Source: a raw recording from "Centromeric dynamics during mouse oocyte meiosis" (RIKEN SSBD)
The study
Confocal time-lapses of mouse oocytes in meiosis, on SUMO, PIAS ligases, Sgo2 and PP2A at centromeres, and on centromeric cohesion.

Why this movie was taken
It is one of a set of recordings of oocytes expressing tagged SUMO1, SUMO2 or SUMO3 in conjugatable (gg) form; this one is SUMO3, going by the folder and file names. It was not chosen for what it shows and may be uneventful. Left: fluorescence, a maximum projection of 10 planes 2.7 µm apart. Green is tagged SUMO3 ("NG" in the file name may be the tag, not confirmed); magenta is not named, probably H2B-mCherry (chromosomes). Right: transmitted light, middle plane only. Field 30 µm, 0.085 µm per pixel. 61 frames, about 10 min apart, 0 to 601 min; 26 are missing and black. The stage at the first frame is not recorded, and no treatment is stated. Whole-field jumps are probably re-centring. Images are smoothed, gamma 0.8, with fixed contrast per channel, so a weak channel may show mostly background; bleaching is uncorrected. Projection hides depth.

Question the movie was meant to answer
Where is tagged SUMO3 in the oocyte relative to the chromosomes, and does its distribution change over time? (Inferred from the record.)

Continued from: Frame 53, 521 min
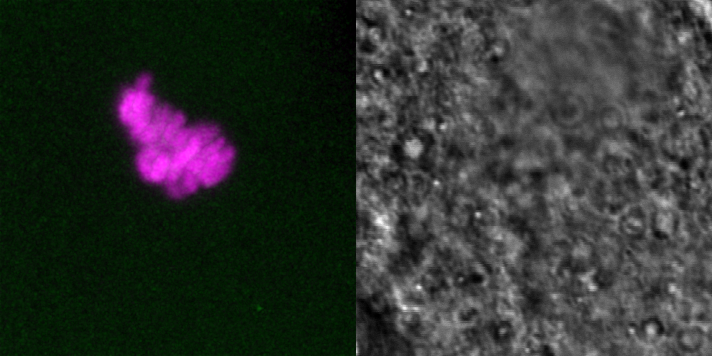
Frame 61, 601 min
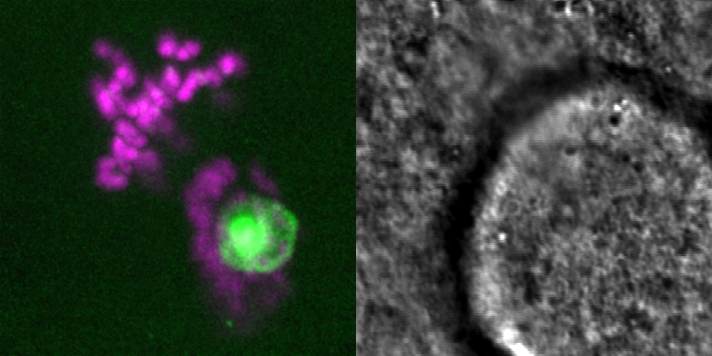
The oocyte has extruded its first polar body: a smooth boundary now encloses a cell probably about 25 µm across beside it, settling what earlier notes left open. The timing of cytokinesis is lost in missing frames.

The two chromosome sets look different. The set along the boundary, probably the oocyte's, has reopened from a bunched mass into compact, short bodies with gaps, as expected for dyads on a forming meiosis II spindle. The other, apparently in the polar body, is dimmer and blurred but still shows strands or rods, so it may simply lie deeper, with some decondensation possible.

Over this dim chromatin, SUMO3 forms a sharply bounded disc about 6.5 µm wide, with a bright rim and a brighter 3 µm core. H2B strands run on through its area, so chromatin is not excluded, and projection cannot say whether it lies inside. In other oocytes of this set a SUMO-rich bar or ring of 5 to 6 µm forms between the two chromosome sets or at the polar body border, so this is probably the spindle midzone or midbody seen face-on; mouse meiotic midbodies have a ring and a cap [PMC10654508]. A partial nucleus importing SUMO3 is a less likely alternative.

The oocyte's dyads now carry discrete SUMO3 spots, the brightest about three times the cytoplasm, on many but not all bodies. They could be centromeric, but pairing is unresolved and no marker confirms it.

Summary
The oocyte moves from prophase I through meiosis I, first releasing its nuclear contents, then aligning and separating homologous chromosomes on a spindle that is unlabelled here. At 0 min the germinal vesicle retains SUMO3 around decondensed chromatin. By 20 min its envelope has broken down, the SUMO3 haze has dispersed and the chromatin has condensed, keeping a weak SUMO3 coat that fades to near background by 110 min. One brighter SUMO3 body, probably a nucleolar remnant, shrinks and is undetectable by 160 min.

Separate bivalents appear by 50 min, spread, and become stretched and parallel from about 70 to 140 min, probably as kinetochores are pulled toward opposite poles. They gather from about 160 min into a near-metaphase plate by 280 min. That plate loosens by 331 min and is repeatedly reshuffled, probably while attachments are corrected. SUMO3 returns to the bivalents from about 381 to 471 min. Homologues separate between 471 and 511 min, hidden by missing frames. By 601 min a polar body has formed; the probable oocyte set contains compact dyads with SUMO3 spots, and a SUMO3 disc overlies the dimmer polar body chromatin.

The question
The movie answers this largely. SUMO3 fills the germinal vesicle at 0 min, with extra signal at one chromatin patch. It stays on whole chromosomes after nuclear breakdown (20 to 50 min), is nearly lost through prometaphase I (a tenth of its 20 min level by 110 min, lowest at about 280 to 341 min), then returns before anaphase I, roughly doubling between 421 and 471 min. It covers the separated sets at 511 and 521 min and forms spots on the dyads at 601 min. H2B does not follow this fall and rise, so channel bleed-through does not explain it.

Whether the late patches and spots are centromeric is open: there is no centromere marker, and a trace pool in mid-prometaphase is not excluded. The signal also cannot separate free from conjugated SUMO3, and the cytoplasmic haze rises late as well.

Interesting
1. SUMO3 leaves the chromosomes in prometaphase I and returns before anaphase I. I am confident of this, and two sister SUMO3 oocytes show the same course. The cause is unknown: SENP deconjugation then renewed ligation, or changing supply of tagged SUMO3. A conjugation-deficient SUMO3, PIAS or SENP inhibition, a centromere marker and endogenous SUMO2/3 staining would help.

2. A sharply bounded SUMO3 disc about 6.5 µm wide, with a rim and bright core, lies over the polar body chromatin (601 min). Its presence is certain. It is probably a spindle midzone or midbody seen face-on, because two sister SUMO3 oocytes build a similar structure between the chromosome sets at cytokinesis, and a SUMO1 oocyte has one near its cortex; a partial nucleus is less likely. Tubulin, MKLP1 and lamin staining would decide.

3. The near-metaphase plate at 280 min loosens by 331 min, regathers by 361 min, and bivalents keep shifting until at least 471 min. This may reflect ongoing attachment correction, or an effect of SUMO3 expression or imaging. I am fairly confident of the movement, but not of its cause. Tubulin and kinetochore imaging, with uninjected and SUMO1 or SUMO2 controls, would test this.

